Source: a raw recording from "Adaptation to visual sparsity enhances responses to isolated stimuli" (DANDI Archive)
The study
The authors image genetically targeted neurons of the motion-vision pathways in the optic lobe of living, head-fixed Drosophila while the fly views light and dark patterns. The optic lobe is built of repeating columns, neighbouring columns serving neighbouring points of the visual field, and splits signals into ON (brightening) and OFF (darkening) pathways. They ask how these neurons adapt to stimulus sparsity: whether contrast changes are rare and isolated or dense.

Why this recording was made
It is one of many, covering several cell types; nobody chose it for what it shows, and it may be uneventful. Tm3 neurons (ON-pathway medulla cells) of a 2-7-day-old female express GCaMP6f (UAS-GC6f/+; Tm3/+; brighter = more calcium). One two-photon plane. Top: fluorescence. Bottom: change from each pixel's median in the clip (grey none, white brighter, black dimmer). The clip is the first minute (0 to 59.69 s) of 15 min: 195 frames, each averaging 4 raw frames, about 0.31 s apart at the stated 13 frames/s (the file also carries a conflicting rate of 3). Background subtracted, smoothed; no added motion or bleaching correction. Speckle is photon noise; paired black and white edges may be tissue motion; faint stripes may be stray stimulus light. Stimulus identity and times, scale and orientation are not recorded.

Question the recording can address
Does Tm3 fluorescence change during this minute, and if so when, where and in what pattern?

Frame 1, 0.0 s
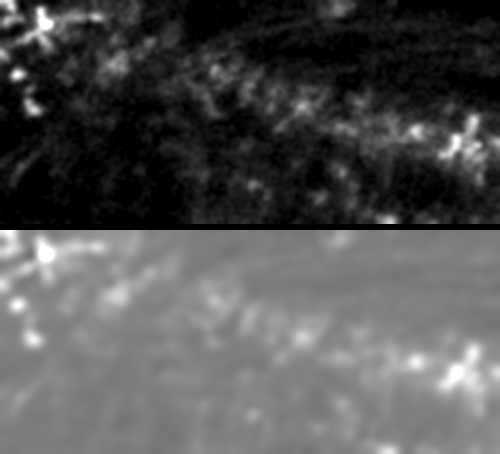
Tm3 neurons are columnar cells of the fly's ON pathway. From other work, they receive input from the lamina neuron L1, whose response to brightening is sign-inverted so that Tm3 depolarises, and they pass a cholinergic signal to T4, the first direction-selective ON cells, and into the lobula. Calcium entering during depolarisation makes GCaMP6f brighter, so fluorescence is an indirect, slower readout of activity. The experiment asks whether these responses rescale when contrast changes are rare or dense.

Here the plane cuts Tm3 processes into a patchy oblique band, probably the arbors of neighbouring columns within one medulla layer, with dimmer puncta below that may belong to another layer. Sharply branched, bright neurites at both ends stand out from the weaker middle; unequal expression, depth or calcium could each explain this.

The cells begin above their typical level for the minute: the band and both bright branched arbors are positive against the clip median, without matching dark edges that would suggest displacement. Calcium is therefore probably elevated across many columns at once, perhaps as a response to light or to the start of scanning, although early bleaching or a slow focus drift could also produce it. How the signal falls should help separate these.

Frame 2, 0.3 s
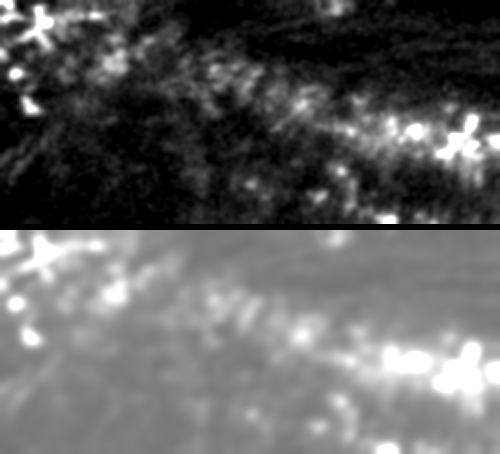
Calcium probably rises further along the whole Tm3 band, and most in the half farthest from the brightest neurite. Within 0.3 s the far half roughly doubles and the half nearer the neurite gains about half again. The branched arbors at both ends, already close to the limit of the display, rise too. The puncta beneath the fast-rising stretch about double with it, although one below the other half barely changes. If they are a deeper Tm3 arbor layer, some columns may be responding along their depth, as expected if depolarisation spreads through each cell.

This rise weakens bleaching as the reason for the high start, since bleaching only dims. Fibres outside the band hardly change, which argues against a uniform increase in illumination. The tissue shifts slightly, so a small focus change could contribute, but the brightening arbor keeps its branching shape and nearly its position.

A broad ON response to light appearing at the start of the recording is plausible: Mi1 cells and other Tm3 cells, recorded in other flies of this dataset, also brighten as their recordings begin. No stimulus time is available to decide between visual light and the start of scanning.

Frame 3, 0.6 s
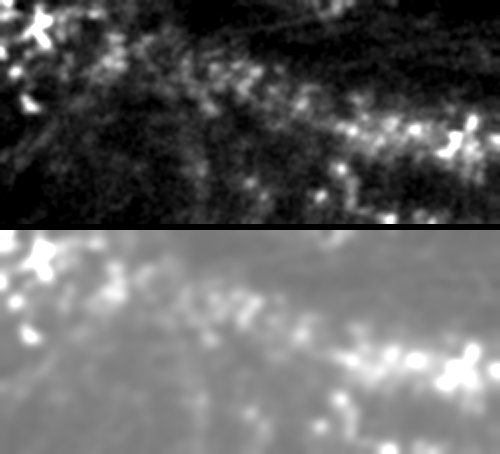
The strongest Tm3 signal eases back while much of the rest of the system is still rising. The branched arbor that brightened most has dimmed, along with the large terminal beside it, yet the half of the band nearer the brightest neurite gains a further 15% or so, so activity looks more evenly shared across columns.

A brief calcium transient could fall this fast: GCaMP6f decays over a few hundred milliseconds in other neurons, and Tm3 responses to brightening are known to be largely transient. However, the arbor dims unequally, with one lobe fading much more than the neighbouring branch, and fine texture changes along the band as the tissue continues to shift. A small focus change could do this as well, so part of the earlier rise may not be calcium.

The puncta beneath brighten instead of falling with the arbor: those under the far half gain about 15-30%, and one farther along, almost unchanged in the previous step, nearly doubles. The deeper layer therefore reaches its peak about one frame after the brightest part of the band. Slower calcium build-up in deeper arbors of the same columns would fit, as would separate cells that respond later. The sustained elevation still has no clear cause.

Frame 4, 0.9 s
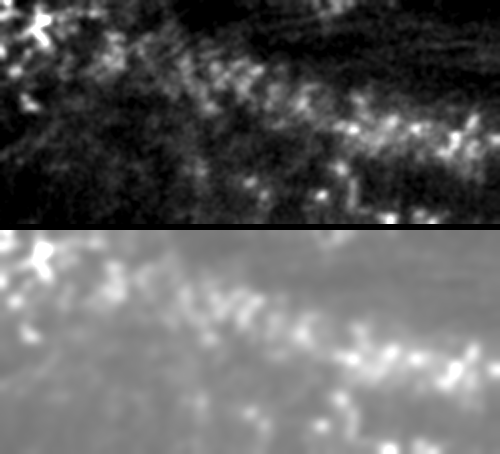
Calcium probably continues to fall in the most active Tm3 processes, while moderately active columns hold or slightly raise their level. The branched arbor above the deeper bright puncta dims clearly, and this time its main lobe, upper branch and neighbouring fine processes all fade. Its outline stays nearly in place, which fits falling calcium somewhat better than the uneven dimming at 0.6 s did. The arbor and isolated terminals at the opposite end dim too, though less.

The middle of the band gains slightly, so uniform bleaching or a drop in illumination cannot explain the pattern. If calcium is the cause, the strongly driven cells are probably clearing it by extrusion and buffering after their input weakened. A slight focus change affecting the two ends more than the middle remains possible.

Most deeper puncta hold the brightness they gained in the last step, apart from slight fading nearest the band. They may therefore belong to other cells, or to compartments where calcium rises and falls later. The band remains above its median for the minute.

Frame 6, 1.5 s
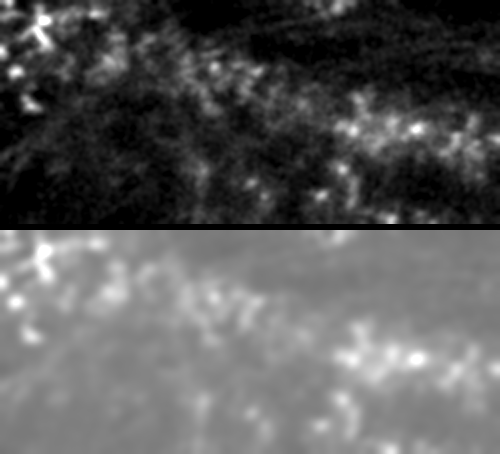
Calcium probably falls further in Tm3, now including part of the mid-band, but the decline is stepwise. The branched arbor above the deeper puncta changes little until about 1.2 s, then dims sharply by 1.5 s. A mid-band patch fades in that same last step, leaving a weak stretch between brighter segments. A single passive decay would not pause like this, so the columns may be receiving varying input, or the focus may have slipped briefly.

The change remains selective: a compact terminal between the fading patch and arbor stays bright, perhaps slightly brighter, and its neighbours hold their places, which rules out a large sideways shift. The opposite arbor also dims and looks thinner, while an isolated terminal near it brightens, so a small depth change is plausible there.

The deepest puncta beneath the fading arbor now dim too, weakening the earlier suggestion that they belong to separate cells or compartments. Much of the band stays above its median.

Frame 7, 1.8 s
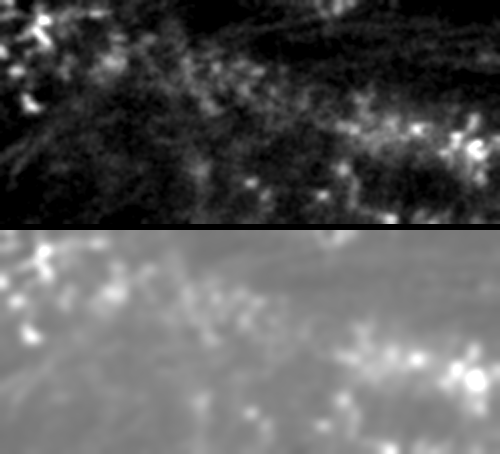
Calcium probably surges in a small group of Tm3 processes at the end of the band farthest from the persistently bright branched neurite, while much of the band keeps declining. Within 0.3 s a faint patch there becomes a bright crescent, and the branches beside, above and below it brighten together. These branches and the neighbouring terminal stay in place, so sideways movement cannot account for the change. GCaMP6f can report a calcium rise this fast. The sharper crescent could still partly reflect a small focus shift.

The adjoining stretch and the mid-band dim meanwhile, so neither brighter illumination nor a shared response across the columns fits. Local excitation of one or a few columns is plausible, perhaps from an ON edge in their part of the visual field, but no stimulus record confirms it. Most deeper puncta hold or fade, so they do not share this surge. The renewed rise favours fluctuating input over a single decay from the start of scanning.

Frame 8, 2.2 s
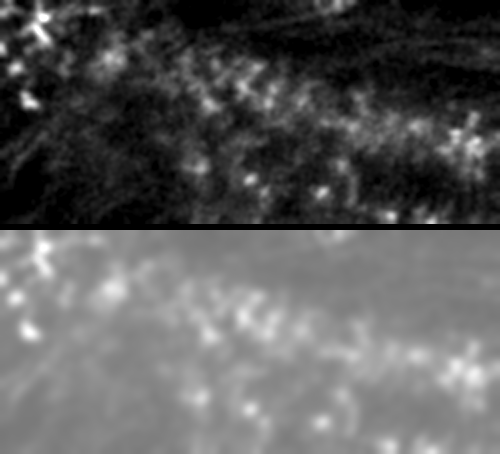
Calcium may now be rising in mid-band Tm3 columns as it falls at the end that brightened at 1.8 s. Several terminals across the middle, faint a moment ago, become distinct bright spots with fine branches, and that stretch gains about two-thirds, while the crescent, its adjoining branches and the compact terminal nearby dim. Opposite changes in neighbouring columns could reflect a contrast pattern crossing their parts of the visual field, but with no stimulus record this remains a guess.

The tissue also moves: deeper puncta and the isolated terminal at the opposite end all shift slightly the same way. That small slide cannot by itself create the new mid-band branches, but an accompanying depth change could bring them into focus and take the crescent out. The surge I described at 1.8 s lasted about one frame, so it is weaker evidence for fluctuating input than I suggested.

The deeper puncta divide along the same line: those below the middle of the band brighten by roughly 40-55%, while the upright branch and the punctum nearest the fading end weaken. Both layers thus change together in the same columns, as expected if calcium is shared along the cells' depth, although the simultaneous slide leaves focus as an alternative.

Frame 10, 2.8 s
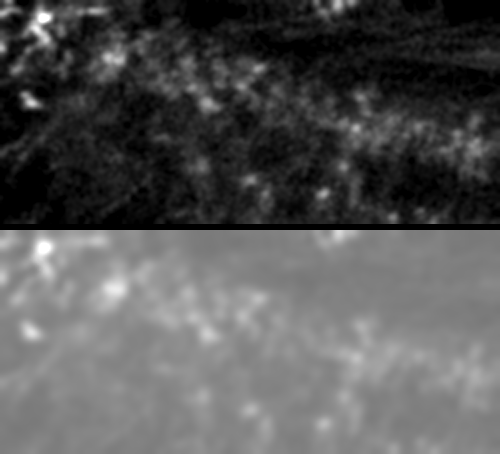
Calcium probably falls across the half of the Tm3 band farthest from the persistently bright neurite. The branched arbor there dims by 2.5 s and again by 2.8 s, while the compact terminal beside it holds through 2.5 s before fading. The mid-band terminals that appeared at 2.2 s fade too, so that rise was as brief as the crescent and is weak evidence for a contrast pattern crossing the columns.

The other half of the band stays well above its median, and a large terminal there holds its brightness, so neither bleaching nor uniformly weaker illumination fits. Less ON drive to some columns, followed by calcium clearance, could explain this.

The deeper puncta nearest the fading arbor drop sharply in the same steps, which would fit Tm3 cells changing calcium along their depth. However, a slight tilt or focus change would do the same, and an upright branch and a spot beneath it sharpen while their neighbours fade, so depth motion remains a serious alternative.

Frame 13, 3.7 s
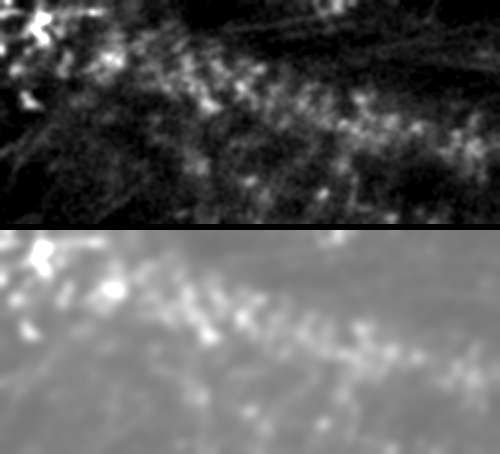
Tm3 columns probably take turns: calcium surges at the band's far end, then rises across most of the remaining band. The end farthest from the persistently bright neurite flares as a compact spot by 3.1 s while the rest of the band stays level or dims slightly. It then fades over the next two frames, a fast-rise, slower-fall course that fits a GCaMP6f transient. By 3.4 s the half nearer the bright neurite brightens, and by 3.7 s the middle, the far half short of that end and the bright neurite join in, the middle by about 75%.

This order skips the middle, so it does not look like one edge sweeping across neighbouring columns. A local ON input followed by a broader one would fit. Mi1 cells of another fly in this dataset, also in the ON pathway, brighten at 3.7-4.0 s as well, so a shared visual event is plausible.

The deeper puncta rise with the broad surge at 3.7 s, by roughly 30-60%, which supports responses shared along depth. Fibres outside the band also regain about a quarter after a one-frame dip, and the band's texture sharpens, so refocusing or a small illumination change may add to the rise without accounting for its size.

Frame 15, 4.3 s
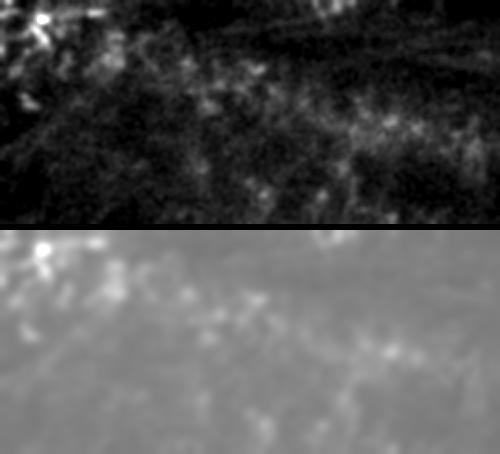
Calcium probably falls across most Tm3 columns at once, ending the broad rise of 3.7 s. The middle of the band and the half nearer the bright neurite dim by 4.0 s and again by 4.3 s, yet still stand at two to two and a half times their median for the minute. The bright neurite itself holds at 4.0 s, then dims and narrows. If ON drive has ended, the cells would be clearing calcium together, and a fall over about 0.6 s is plausible for GCaMP6f.

The decline is not uniform. A small terminal on the mid-band's outer side and two in the far half stay distinct, and the cluster beyond the band barely changes, which argues against a simple loss of illumination.

The deeper puncta decline over the same two frames, most strongly below the half nearer the neurite, where the rise above them had been greatest. They rose and fell with the band, which fits shared calcium along the cells' depth. Focus may still contribute, since one punctum fades while its immediate neighbour sharpens.

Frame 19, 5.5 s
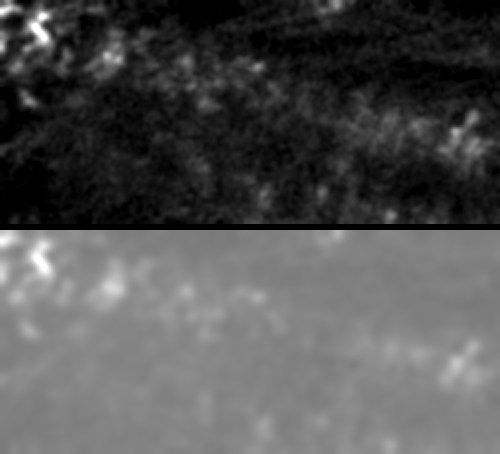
Calcium probably rises again at both ends of the Tm3 band while columns between them keep clearing it. The far end brightens as a compact spot at 4.9 s, fades by 5.2 s, then flares as a branched group at 5.5 s. The neighbouring far-half arbor, still bright at 4.6 s, fades along with the upright branch below it, so a common increase in illumination cannot explain the flare. The differing shapes suggest that separate processes are driven in turn, or that focus shifts between them.

The bright neurite makes focus harder to dismiss. Its side branch and bright swelling dim through 4.9 s and nearly vanish by 5.2 s, yet at 5.5 s only its oblique segment and nearby fragments rebound strongly. Local calcium entry could do this, but so could a slightly different optical section.

The large terminal beside that neurite and the isolated one below it largely hold. Most deeper puncta weaken, adding no support for a flare shared along the cells' depth.

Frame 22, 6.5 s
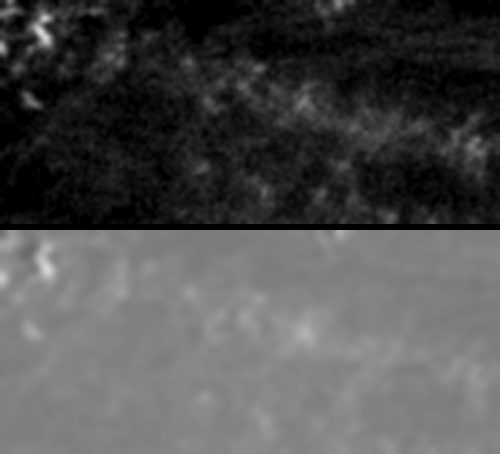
Calcium probably rises in successive stretches of the Tm3 band, stepping from the far end toward its middle. The branched flare at the far end fades by 5.8 s as the adjoining far half becomes more evenly bright. At 6.2 s the signal concentrates nearer the middle, and by 6.5 s that patch dims while a mid-band spot, barely visible before, stands out. A brightening pattern crossing neighbouring columns' receptive fields could produce this order, but a terminal cluster closer to the bright neurite also strengthens at 6.2 s, out of sequence, and there is only one pass.

Several puncta and an upright branch beneath the far-half patch brighten with it at 6.2 s and fade by 6.5 s, giving some renewed support to shared responses along the cells' depth.

The large terminal near the bright neurite holds at 5.8 s, then drops sharply, probably as calcium clears. The neurite dims too, with a dark edge by 6.5 s suggesting slight movement. That small slide runs opposite to the activity's steps, so it does not create them, though a focus change could contribute.

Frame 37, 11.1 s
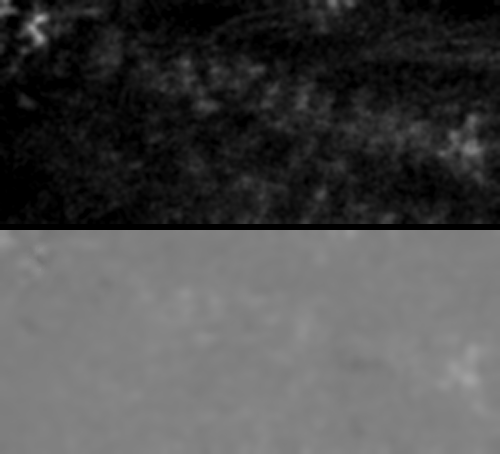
Tm3 calcium continues to settle, and probably rises again locally in the far half. The far-end arbor brightens briefly at 7.1 s and the bright neurite at 7.4 s. By 8.6 s the far half and far end lie at their usual level for the minute, but the half nearer the neurite and its large terminal are still about 1.5 times theirs. The elevated start therefore fades at different speeds along the band. A response to light or scan onset that adapts would fit. Fibres outside the band have kept a nearly constant brightness since about 1 s, so bleaching or failing illumination is unlikely to explain most of the decline; slow focus drift remains possible.

The far end and adjoining half then brighten again from 9.2 s to about 1.5 times their median, joined near 10.2 s by terminals in the nearer half. By 11.1 s the far-end arbor is the most clearly raised, suggesting renewed drive to a few columns. The puncta and upright branch beneath the far half nearly double with it at 9.8 s, consistent with shared responses along the cells' depth, although sharper texture then also fits refocusing.

The neurite shifts slightly and the isolated terminal fades, so movement remains plausible there. The stepping order at 6.5 s does not clearly repeat, so it still offers little evidence for a moving pattern.

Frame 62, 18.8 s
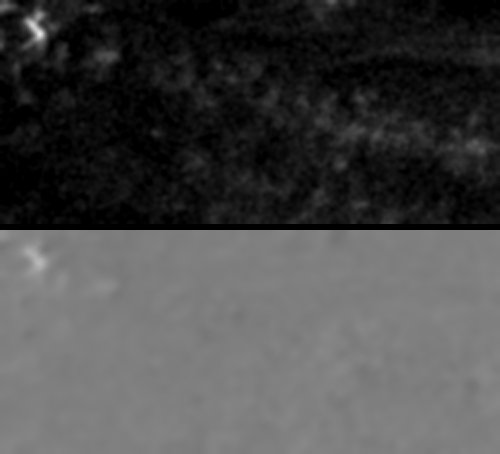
Tm3 columns respond together once more and then settle near their usual calcium level. At 12.6 s the half of the band nearer the bright neurite and the middle jump within one frame to nearly twice their median, and the punctum below them rises equally. The signal then moves toward the neurite: the large terminal peaks at 12.9 s and the neurite at 13.2 s, after the first columns have already fallen. The far half takes no part. A brightening pattern crossing neighbouring columns' receptive fields would give this order. Mi1 cells of another fly in this dataset peak at 12.9 s, which supports a shared visual event, although the stimulus itself is not recorded.

Middle columns and a deeper punctum flash again at 13.8 s, and weakly at 16.0 s. The far-end arbor fades through 12.3 and 13.5 s and is close to its median by 14.8 s. Over several seconds that decline is too slow to be GCaMP6f decay after one brief transient, so input probably tapered or repeated, or focus drifted.

The bright neurite falls below its median by 17.5 s and rebounds by 18.8 s. Paired bright and dark edges at 12.3 and 16.3 s show it moving, and by 18.8 s its shape has changed, so part of its variation is a different optical section.

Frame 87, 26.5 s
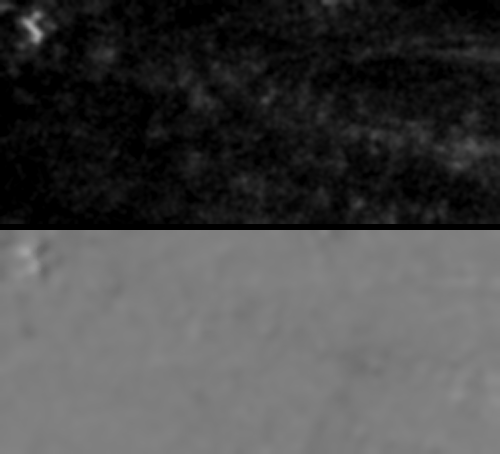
Tm3 calcium sweeps along the band twice, in opposite directions. At 19.1 s the bright neurite and large terminal surge, the terminal to 2.6 times its median. The nearer half and middle follow at 19.4 s to about 1.7 times, and the signal reaches the start of the far half by 19.7 s. At 25.2 s the middle rises first, to 1.8 times, joined by the nearer half; the large terminal and neurite follow at 25.5 s, as at 12.6 s. Successive columns would brighten this way if an ON pattern crossed the visual field one way and then back.

With 12.6 s, these rises fall about 6 s apart. Mi1 cells of another fly in this dataset respond at nearly the same times, 19.4 and 24.9 s, with their own order along the tissue also reversing. A repeating visual stimulus is therefore likely. Fibres outside the band do not rise by more than about 10%, so stray light does not explain the surges.

Between the sweeps a compact far-half patch brightens at 23.4-24.0 s, with puncta and an upright branch below it. A different cluster, below the middle, joins the 25.2 s rise. Each partner lies roughly perpendicular to the active stretch, as expected of Tm3 processes crossing layers within a column. The neurite also shows paired edges at 26.5 s, so motion adds to its changes.

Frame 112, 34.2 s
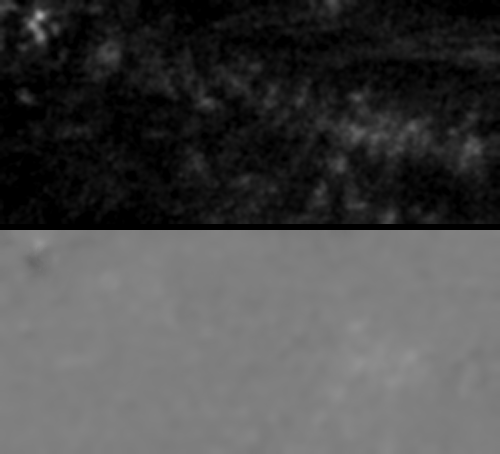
Tm3 calcium first flares twice in a few far-half columns, then sweeps across most of the band. Two neighbouring terminals and a nearby outer spot rise to about 1.8 times the local median at 27.4 s, sink, and rise again at 28.6 s before returning to baseline by 29.5 s. The puncta and upright branch beneath them double in both flares, while the rest of the band stays level. Repeated local ON drive to these columns fits, and the paired repeats strengthen the case for shared responses along depth.

At 31.1 s the bright neurite and large terminal surge to twice their median; the nearer half peaks at 31.4 s at 2.2 times, with the middle, and the far half follows at 31.7 s. This repeats the order of 19.1-19.7 s, some 12 s later and about 6 s after the reversed sweep. Mi1 cells of another fly in this dataset peak at 31.4 s too. A visual pattern that crosses these columns back and forth is the likeliest cause, though the stimulus itself is not recorded. GCaMP6f then falls within about half a second, as expected for transient ON responses.

The far half and its deeper partners rise moderately once more at 33.8-34.2 s. The neurite still shows paired edges at times, so motion continues to affect it.

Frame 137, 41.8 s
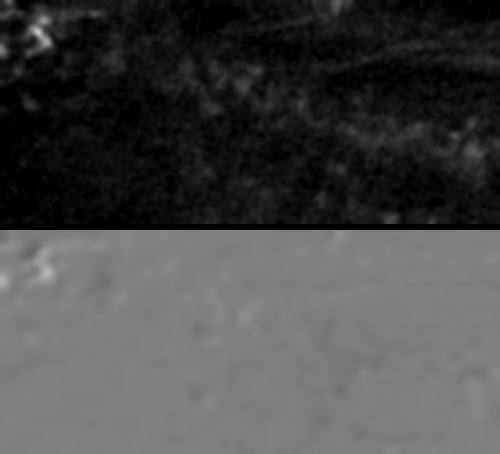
The regular Tm3 response comes round again, but weakly. At 37.2 s the half of the band nearer the bright neurite rises to about 1.4 times its median and is back to baseline by 37.8 s. It comes about 6 s after the 31.4 s sweep, and Mi1 cells of another fly in this dataset also peak at 37.2 s. The last of the rise lies toward the neurite, as it did at 25.5 s, although the change is too small for the direction to be secure. A smaller response than 6 s earlier could mean weaker drive from this part of the stimulus, or that the responding processes lie partly out of focus.

The tissue does look different here. Much of the band and the puncta beneath it sit below their median from about 36 to 41 s; the upright branch and puncta under the far half drop to about half by 38.2 s and return with the band at 39.4 s. Lower calcium in those columns would explain this, but the far end also dims and blurs, so a brief focus shift could weaken both layers together.

The bright neurite stays mostly below its median from 35.4 to 40.6 s, then rebounds at 41.5-41.8 s with a changed outline, a new fine process and a bright neighbour. This fits a new optical section better than calcium entry alone.

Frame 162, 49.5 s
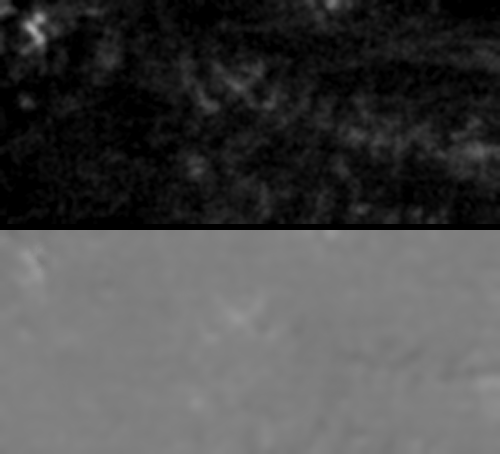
Tm3 calcium sweeps along the band again, from the bright neurite toward the far half. The neurite peaks at 43.4 s, when the far end also brightens separately. The nearer half doubles its level at 43.7 s, the middle follows at 44.0 s and the far half at 44.6 s, slower than the sweep at 31.1-31.7 s. Mi1 cells of another fly in this dataset peak at 43.7 s, so a repeating visual pattern remains the likeliest cause.

The deeper layer follows the same sequence. The punctum below the nearer half and middle more than doubles at 43.7 s, whereas the puncta and upright branch below the far half rise only at 44.6 s, with the columns above them. A focus shift would not be expected to travel along both layers together, so this is good evidence that Tm3 columns respond along their depth.

Other changes are small and isolated: a deeper punctum at 46.2 s, the far end at 46.5 s and the isolated terminal at 48.3 s, the last probably with some tissue movement. At 49.5 s fine crossing branches in the middle begin to stand out again with the punctum below them, about 6 s after the last sweep, while parts of the far half dim.

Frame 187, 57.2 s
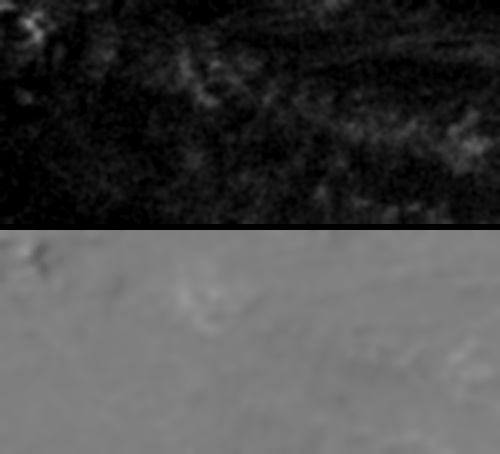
Tm3 calcium passes along the band twice more, in opposite directions. The crossing mid-band branches and the punctum below them peak at 49.8 s, a modest rise, and the bright neurite follows at 50.2-50.5 s at twice its median. At 55.1 s the order is reversed: the neurite surges first, then the large terminal at 55.4 s, the nearer half at 55.7 s and the far half at 56.0 s. Passes have thus alternated in direction since 12.6 s, about 6 s apart. Mi1 cells of another fly in this dataset peak at 49.2 and 55.7 s and also reverse their order each time. An ON pattern moving back and forth across the visual field is the likeliest cause, although no stimulus record confirms it.

Other columns respond outside this rhythm. The far end flares at 50.8 s and the adjoining far half at 51.1 s; the far half rises again at 53.5 s. A separate flare at the far end accompanies the 55.7 s rise, out of order, so the sweep does not account for every column.

The upright branch and puncta beneath the far half rise by half or more with it at 53.5 and 56.0 s, and less at 51.1 s. This continues the depth pairing seen at 44.6 s. By 57.2 s most of the band is near its median.

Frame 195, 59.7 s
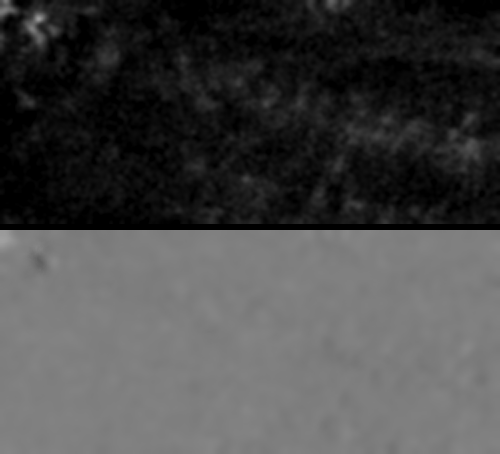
Calcium probably surges once more in a few far-half Tm3 columns, then falls, leaving the band near its median at the end of the minute. The terminals toward the bright neurite lose their rise by 57.8 s. A deeper punctum under the far half brightens at 58.5 s; at 58.8 s the far-half patch above it peaks, with the upright branch between them standing out, and by 59.4 s most of this has faded. That continuous path supports a response shared along the cells' depth. The punctum's 0.3 s lead is too long for spread within a cell, so focus or differing calcium dynamics may contribute. The punctum below the mid-band brightens at 58.2 s with only a weak rise above it, so coupling is not complete.

This small surge falls between the regular passes, like the other far-half flares, and Mi1 cells of the other fly show no peak then.

Over the minute, Tm3 fluorescence falls from a raised start and then rises about every 6 s from 12.6 s, crossing neighbouring columns in alternating directions. That timing, shared with another fly, makes a visual ON response likely, while the irregular far-half flares remain unexplained.

